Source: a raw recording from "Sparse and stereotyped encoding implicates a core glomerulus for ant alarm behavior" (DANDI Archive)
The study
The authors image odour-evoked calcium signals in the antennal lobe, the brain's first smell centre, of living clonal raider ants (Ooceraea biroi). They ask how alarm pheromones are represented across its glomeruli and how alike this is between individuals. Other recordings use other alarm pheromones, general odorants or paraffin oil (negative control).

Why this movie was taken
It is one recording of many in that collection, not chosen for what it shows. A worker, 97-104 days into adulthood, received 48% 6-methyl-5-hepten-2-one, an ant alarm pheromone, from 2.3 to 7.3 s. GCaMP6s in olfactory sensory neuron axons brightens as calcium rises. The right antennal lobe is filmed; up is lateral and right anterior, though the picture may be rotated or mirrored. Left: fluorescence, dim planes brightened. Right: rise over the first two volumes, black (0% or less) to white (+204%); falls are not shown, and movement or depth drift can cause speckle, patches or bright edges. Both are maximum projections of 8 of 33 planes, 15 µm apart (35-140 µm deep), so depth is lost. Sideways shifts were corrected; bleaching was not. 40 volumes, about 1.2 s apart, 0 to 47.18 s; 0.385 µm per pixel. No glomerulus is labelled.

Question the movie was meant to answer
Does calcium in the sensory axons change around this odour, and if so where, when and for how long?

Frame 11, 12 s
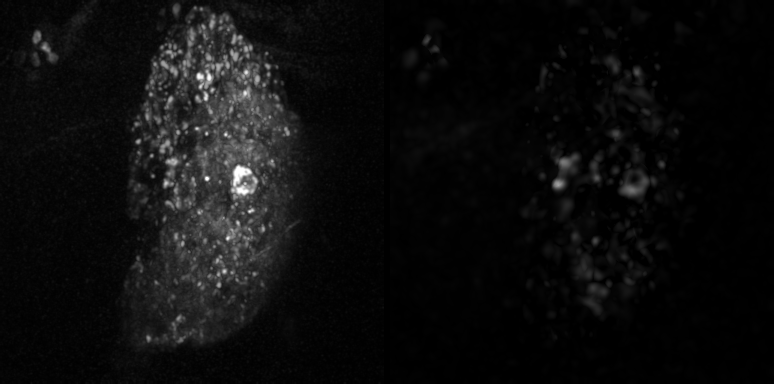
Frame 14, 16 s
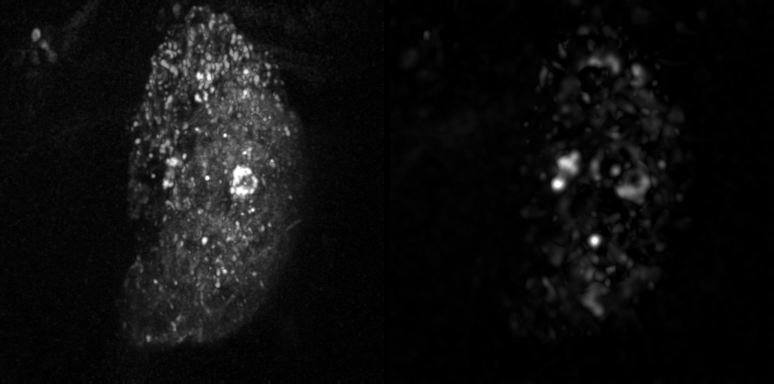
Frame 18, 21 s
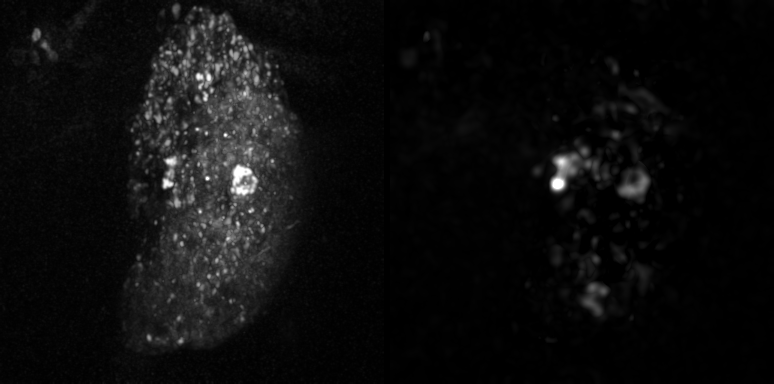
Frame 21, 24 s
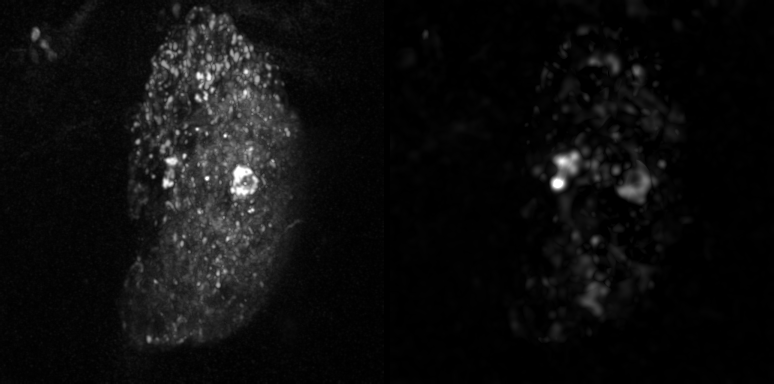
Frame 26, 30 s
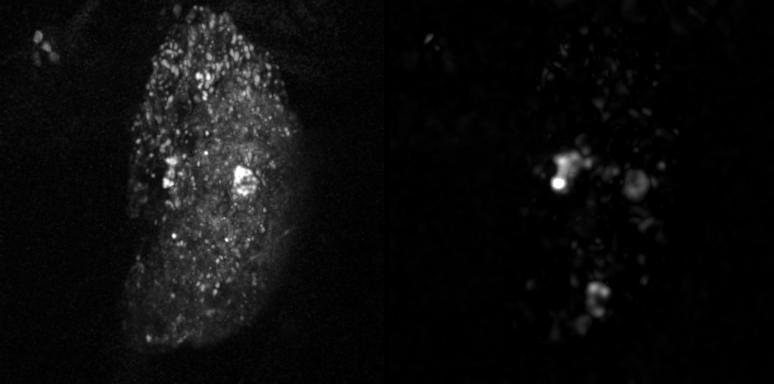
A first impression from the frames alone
Sensory axons that take up calcium only after the pheromone pulse and hold it for over half a minute. Seen: no rise at this site at 10 s. The pair appears at 11 s, peaks near 21 s (about 178% in the lower body), stays high to about 39 s, and falls to about 71% by 47 s. The pulse ended at 7.3 s. The signal survives many depth changes, and the depth at 10 s and 21 s looks similar while the signal is opposite. Known: GCaMP6s decay alone is far too short for this plateau. Inference: the axons may keep firing through lingering concentrated odour, receptor activity that outlasts the odour, or local facilitation in the terminals. A late start after offset could also mean these axons were held silent while the odour was strong (depolarisation block or presynaptic inhibition) and were released as it thinned. It could also be spontaneous firing.

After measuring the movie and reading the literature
Slow, long glow near an alarm-scent puff
In one ant, a pair of spots in the smell centre lit up a few seconds after an alarm-scent puff and stayed bright for half a minute, but in a second trial of the same scent they lit up earlier, and before a third scent they were already bright.

What could not be tested comes first. No paraffin-oil movie, odour measurement, trial order or 3D-registered trace was available, so the cause of this signal is untested. The source paper could not be opened.

What is seen: in one ant a pair of joined bodies on one flank of the antennal lobe is dim through 9.7 s, brightens at 10.9 s, reaches the display ceiling (204%) near 20 s, holds to about 41 s and is half down at 47 s. The raw panel shows the same step. Drift in depth does not explain it: volumes 9 and 18 agree outside the pair (r = 0.92) with the pair at 1% and 202%, and volumes 10-17 match earlier ones and still differ by 55-202 points. The maximum over 8 of 33 planes could hide a dip or a weak early response, but is unlikely to have made the plateau.

The claim that these axons respond only after the pulse does not hold as a property. In the same ant, the late start occurs in 1 of 2 trials of this odour. In the other trial the pair is at 178% in the volume starting at 7.3 s, a level reached only near 14 s in the main movie. That volume is at the nominal end of the pulse, so the time is borderline, but the rise must have begun earlier. The plateau does repeat, in 2 of 2. In a third movie of this ant, with hexanol, the pair is bright before any odour, so this site is not always at rest when a trial begins.

Timing is also uncertain. The lab's follow-up paper reports a 3 s valve delay and treats frames 1-5 as before typical responses, and hexanol responses in this ant begin at about 6-7.3 s. In another ant given the same odour, a different site passes half-maximum at 10.9 s and stays up to 47 s. A late start may therefore partly reflect delivery. Against a general late arrival, a third ant's flank response is at half-maximum by 4.8 s.

I favour an odour-driven plateau of variable latency (45%), over spontaneous or carried-over activity (30%), late delivery (13%), and an OFF response or release from block (10%). The nearest known result that I opened is minutes-long firing of fly sensory neurons after a brief odour (PMC4735300); off and prolonged responses are also common in fly sensory axons (PMC5960692). What is left as new is small: an ant example, in one animal, with a variable start.

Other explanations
1) Spontaneous up-states or carry-over not locked to this odour, about 30%. FOR: pair bright before odour in 1 of 3 same-ant movies; late rise in that movie from 130 to 165 raw units between frames 37 and 40 (mutual r 0.83-0.91, so depth is only roughly matched); variable latency. AGAINST: 2 of 2 trials of this odour rise near the pulse. Carry-over from an earlier trial and spontaneous firing cannot be separated without trial order.
2) OFF response or release from block or inhibition while the odour is strong, about 10%. FOR: no rise through 9.7 s in this movie; a late plateau at another site in rec_16005366. AGAINST: same ant, odour and dose, already 178% in the volume starting at 7.3 s in rec_16003881. That volume begins at the nominal end of the pulse and lasts about 1.2 s, so it is a borderline time; the rise must still have begun earlier if it climbs as it does in the main movie (inference). No clear dip is seen in the raw trace, but an 8-plane projection is a weak test for one.
3) Late or uneven odour delivery in this trial, about 13%. FOR: another ant's first clear response to the same odour also passes half-maximum at 10.9 s; other sites in the main movie rise slowly from 6-10 s. AGAINST: those sites lead the pair by a few seconds. It may combine with the main reading.
4) Depth drift or display effect, about 2%.

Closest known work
Nearest: PMC4735300 (opened, passages). Fly Or42b neurons keep firing for minutes after a 0.5 s pulse of certain odorants. Same: sensory activity far outlasting a brief odour. Differs: fly spikes, other odours, activity begins with the pulse.
PMC5960692 (opened, passages). Fly sensory axon calcium: on, off and prolonged responses at medians of 25, 44 and 27%. Same: after-odour calcium in sensory axons, off-only responses common. Differs: fly, 10 s odours, most positive responses at baseline within the 20 s recording.
PMC11265976 (opened). Same species, sensor and method; other alarm compounds; no late start reported in the parts read.
PMC13733831 (abstract only). Spontaneous calcium events in the same species' sensory neurons, in pupae.
Left as new: an ant example with a plateau over half a minute and a variable start, in one animal.

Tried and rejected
Depth drift (matched frames), bleaching or gain (steady lobe median) and small sideways misalignment (maximum within 6 px) do not account for the step. 'Only after the pulse' as a property of these axons is rejected: late in 1 of 2 trials of this odour. GCaMP6s decay alone is too short for the plateau (established knowledge). Corrected from my first draft: late start with plateau is not absent elsewhere, since one other ant shows it at another site; the latency difference between trials is about 6-7 s at equal response level; the 7.3 s time in the second trial is borderline. Not possible: paraffin oil, odour sensor, trial order, signed 3D traces.

